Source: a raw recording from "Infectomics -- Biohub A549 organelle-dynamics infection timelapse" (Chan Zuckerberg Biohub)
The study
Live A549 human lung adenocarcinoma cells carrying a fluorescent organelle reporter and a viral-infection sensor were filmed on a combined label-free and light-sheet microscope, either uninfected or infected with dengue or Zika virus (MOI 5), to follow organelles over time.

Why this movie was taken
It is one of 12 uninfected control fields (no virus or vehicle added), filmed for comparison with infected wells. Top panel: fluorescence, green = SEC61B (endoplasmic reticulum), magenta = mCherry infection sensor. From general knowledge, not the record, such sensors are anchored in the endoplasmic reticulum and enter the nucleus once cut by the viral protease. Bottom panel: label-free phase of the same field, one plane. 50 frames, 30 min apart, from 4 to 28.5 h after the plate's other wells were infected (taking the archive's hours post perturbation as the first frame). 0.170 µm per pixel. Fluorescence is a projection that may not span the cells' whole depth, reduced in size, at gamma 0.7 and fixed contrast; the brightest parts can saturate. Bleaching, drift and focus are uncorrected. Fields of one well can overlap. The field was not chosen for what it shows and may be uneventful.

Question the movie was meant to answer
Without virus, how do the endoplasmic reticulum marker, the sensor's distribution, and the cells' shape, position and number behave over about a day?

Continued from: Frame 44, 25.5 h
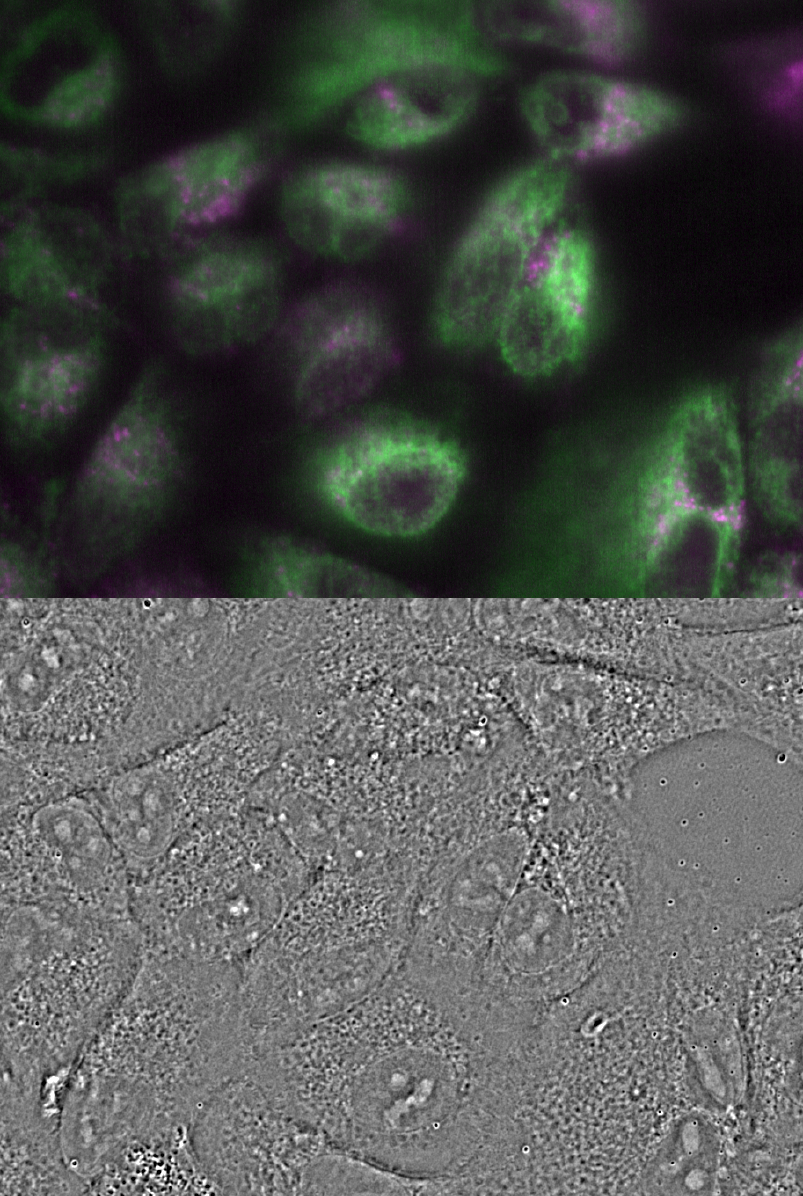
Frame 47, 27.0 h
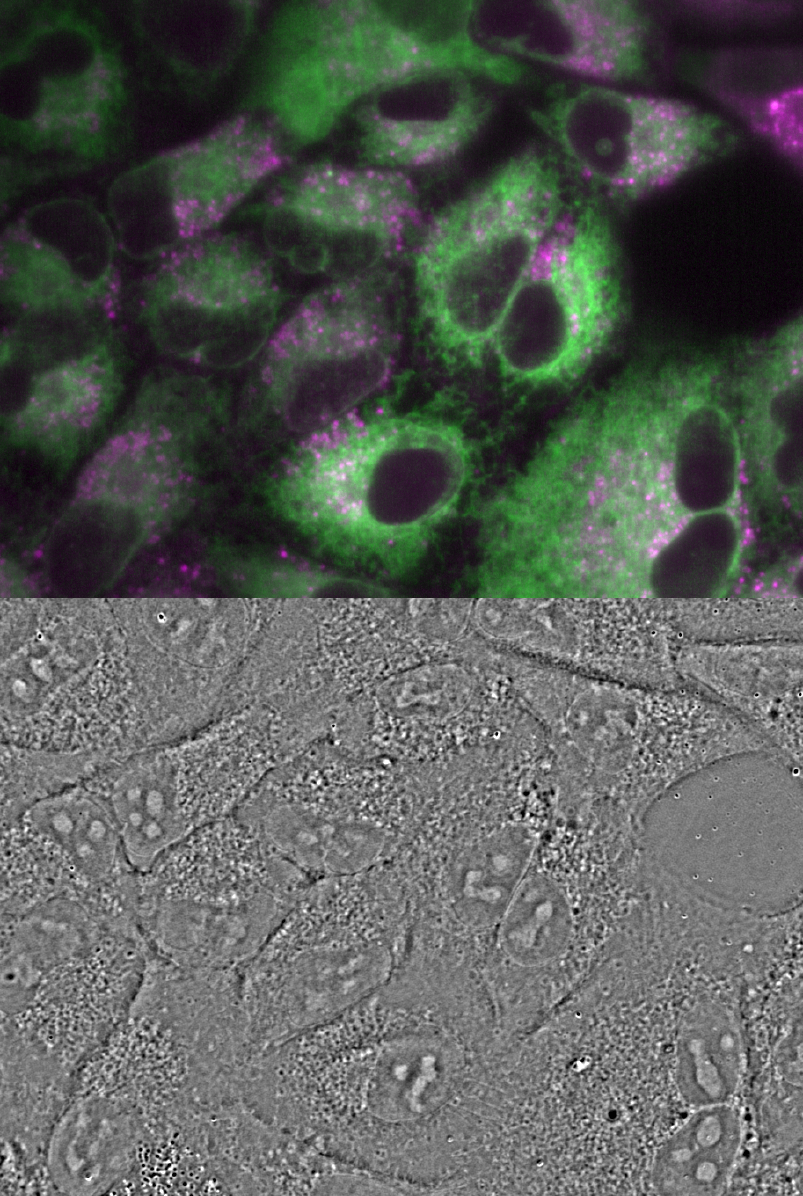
The uninfected cells have probably kept their shape and ER spread. Phase shows steady, flat bodies, while SEC61B unfolds step by step from nuclear roofs at 25.5 h to closed rims and branching peripheral tubules by 27.0 h, as expected of a descending section rather than new ER growth. The order follows cell height: the tall central and paired nuclei clear by 26.0 h, the edge daughters only at 26.5–27.0 h.

In the seventh division's gap-side daughter, the small SEC61B ring stays well inside the dark nucleus through three successive sections, again as an envelope invagination would. The cell left of the edge pair has a related shape: an SEC61B septum divides its nucleus into two lobes, matching a notched outline in phase, and at 27.0 h a small ring appears at the septum. Its nucleus re-formed only about 7 h ago, so lobing and inpocketing seem common in these cells. The paired nuclei touch across one SEC61B line while broad ER extends beside both, again supporting a binucleate cell.

More sensor puncta come into view, some well away from nuclei, but none fills a nucleus. I see no new division or death.

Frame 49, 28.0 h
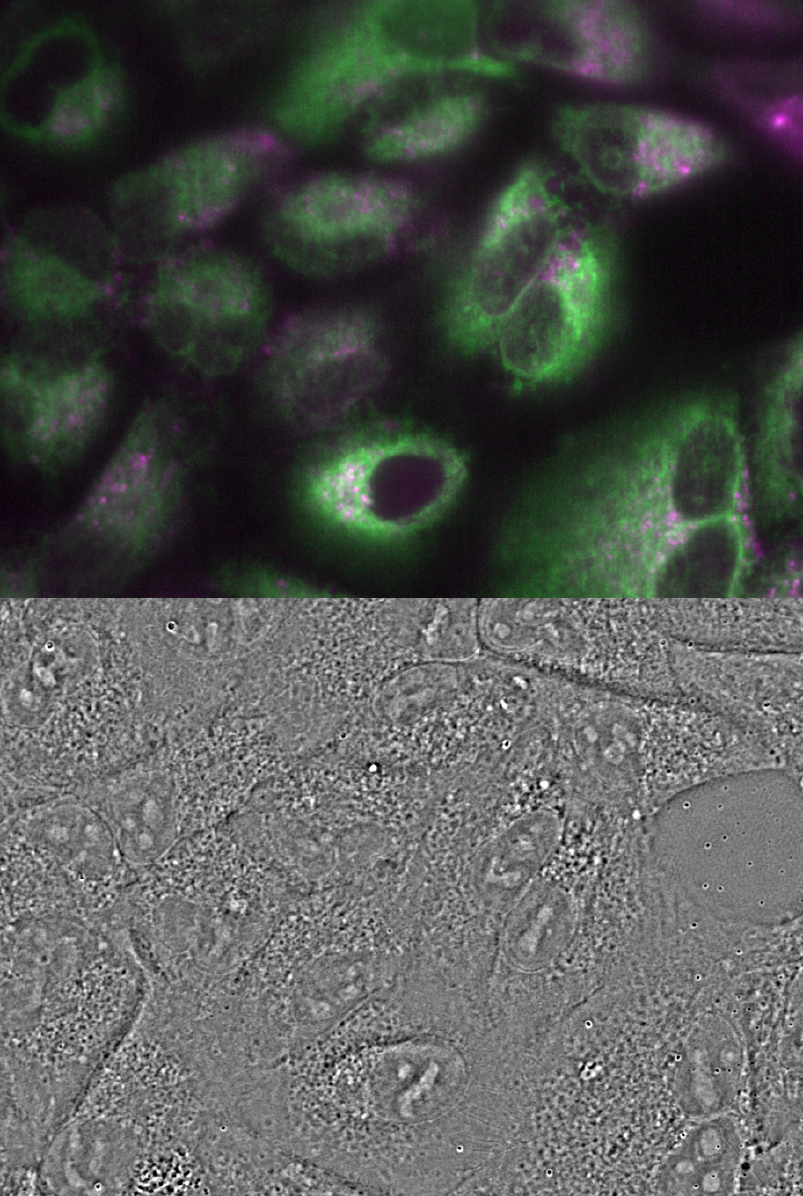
The uninfected cells mostly keep their shape and ER spread, while one may be gaining height. As the section climbs, peripheral tubules drop out and SEC61B mottles the nuclear roofs, first in the edge daughters at 27.5 h and then in the paired nuclei by 28.0 h. Only the bright central nucleus stays fully dark. At 21.5 h this nucleus was itself covered by mottled ER, so the cell has probably thickened relative to its neighbours, and phase now shows a sharper, spindle-shaped border around it. It could be an early step toward mitotic rounding, but its nucleoli remain, so it is still in interphase.

In the gap-side daughter, the small SEC61B ring persists as the section rises to the nuclear roof, supporting a columnar envelope invagination. The ring left of the edge pair is lost. The upper edge nucleus slides along its sister toward the gap, which barely changes. Sensor puncta stay juxtanuclear, no nucleus fills with mCherry, and I see no new division or death.

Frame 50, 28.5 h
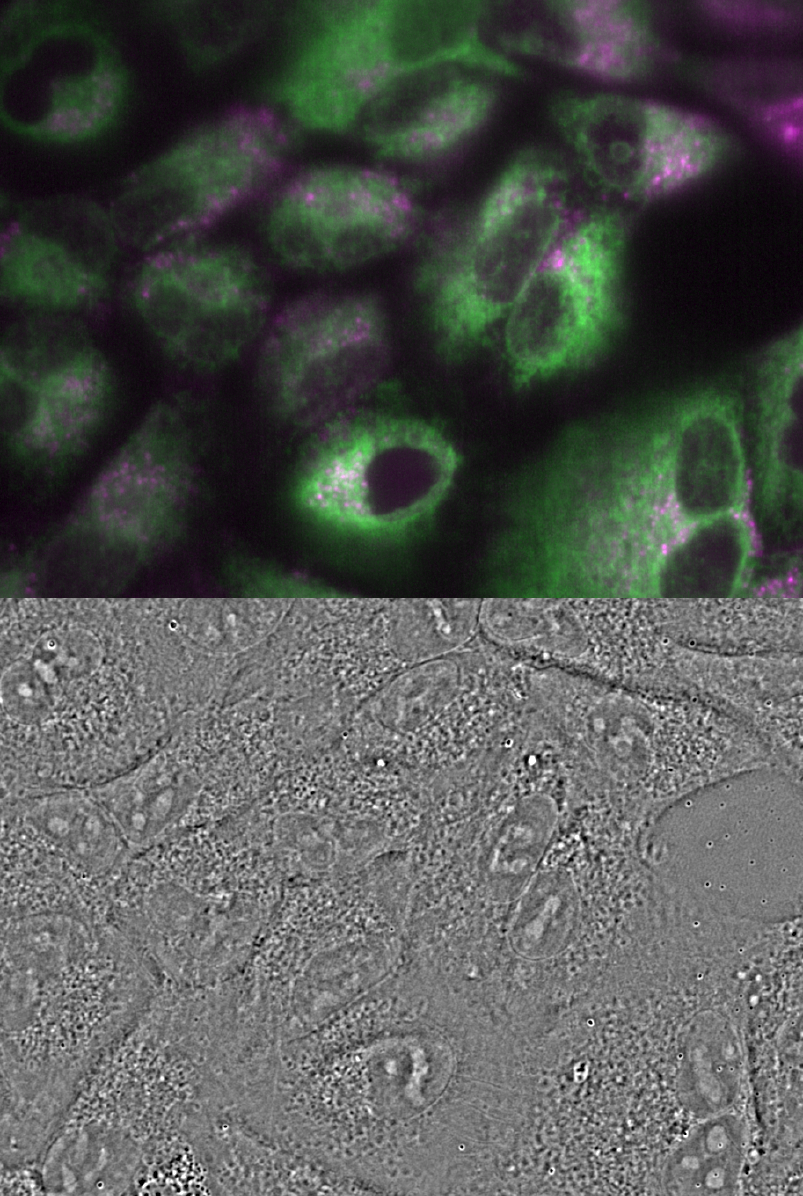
The uninfected cells end the day in interphase, with no new division or death in this half hour. The bright central cell keeps its nucleoli, and its sharp spindle-shaped phase border softens rather than rounding further, so the early mitotic rounding I suggested at 28.0 h is not supported; it may have contracted briefly. Its dark nuclear area narrows inside a broader ER collar, probably as the section nears the nuclear summit.

In the gap-side daughter, the SEC61B ring persists inside the nucleus, again fitting an envelope invagination. Between the edge daughters, sensor puncta gather into a tighter cluster, as lysosomes moving along microtubules would, although focus contributes. The central nucleus has only a faint mCherry haze, no stronger than before, and no nucleus fills.

Across the day, cells moved, narrowed the gap and divided seven times. ER appearance varied mainly with mitosis and focus, while the sensor stayed in cytoplasmic puncta.

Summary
Uninfected A549 cells live as a loosely joined, motile and cycling sheet. Their SEC61B-marked ER runs from the nuclear envelope through a dense juxtanuclear mass to branching peripheral tubules. From 4 to 28.5 h, cells moved against one another and narrowed the open gap, from roughly 1,800 µm² in view at 7.5 h to 1,100 at 10.5 h, 600 at 17–20 h and 300–400 at the end; thin lamellae and recurring ruffles (to about 13.0 h) probably drove this. Large vacuoles that appeared and shrank at 8.5–10.5 h and 11–12 h were probably macropinosomes.

Seven divisions were seen, at about 9–9.5, 14–14.5, 15–15.5, 18–18.5, 19–19.5, 20–21 (left margin, partly in view) and 22–23 h. Two more cells rounded up at the field edge (6.5–7.0 and 22.5 h) without a division being visible. Mitotic cells rounded while ER surrounded the chromosomes; daughters then rebuilt nuclear rims and flattened, usually within one to two hours, though the last pair took longer. Other large ER changes, as at 7.0, 16.5–17.0 and 21.5 h, came with unchanged phase bodies and were probably focus. Bright sensor puncta stayed cytoplasmic and passed to daughters, alongside a dimmer pool that follows the ER and nuclear rim. No death was evident.

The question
The movie answers partly. It is clear on the sensor: mCherry stays in mostly juxtanuclear puncta and a fainter ER pool, and fills no nucleus in any frame, even after divisions break and rebuild the envelope (9.0–10.5 h, 22.0–25.0 h). A central nucleus keeps only 0.08–0.18 of full scale, against 0.4–0.7 in filled nuclei of a dengue-infected field. The share of mCherry in sharp puncta falls from about 15% to 7–8% while the total holds, but a second field of the well changes little, so focus or cell mix may explain it. Shape is also clear: cells stay spread except during mitosis and brief contractions. Cells change neighbours and narrow the gap (7.5, 10.5, 17.0 h), but stage drift of several µm at 17.0 h and a gap running off the field limit exact measurement. Number rises by seven visible divisions, although cells crossing the field edge blur the net count. ER architecture is readable at 4.0, 10.5 and 24.0 h; changes in SEC61B amount are not, because focus and bleaching are uncorrected.

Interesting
1. One cell probably keeps two nuclei in shared ER from 4.0 to 28.5 h without entering mitosis while seven others divide. It may be a product of failed cytokinesis. A549 cells have wild-type p53 [PMC6835885], which extra centrosomes can activate [PMC5287111], but whether tetraploidy itself arrests cells is disputed [PMC554097], and one day is short. I am fairly confident of two nuclei, unsure of arrest. Membrane and DNA labels, p21 staining and longer filming would test it.

2. Sensor puncta gather beside nuclei, and the seventh division gives one sister about 80% of the punctate signal but under 60% of the SEC61B (23.0–23.5 h); in three other pairs the puncta roughly followed SEC61B just after the split. The sensor may be turned over in lysosomes, with occasional uneven inheritance setting cell-to-cell background. The bias looks real in that pair; lysosomal identity is moderately likely. LAMP1 staining, degradation inhibitors and sister-pair quantification would test both.

3. Small SEC61B spots or rings lie inside nuclei for hours. The upper elongated cell carried one, on and off, from 5.0 to 21.5 h; after it divided, one daughter showed a ring of about 3 µm at the nuclear margin at 24.0 h and inside the nucleus by 25.0–28.5 h. They are probably envelope invaginations, a known form of nucleoplasmic reticulum [PMC9243388]. Because the mother had one before mitosis, imperfect reassembly need not be the cause; a micronucleus is less likely. Confocal stacks with lamin and DNA labels, tracked through mitosis, would decide.

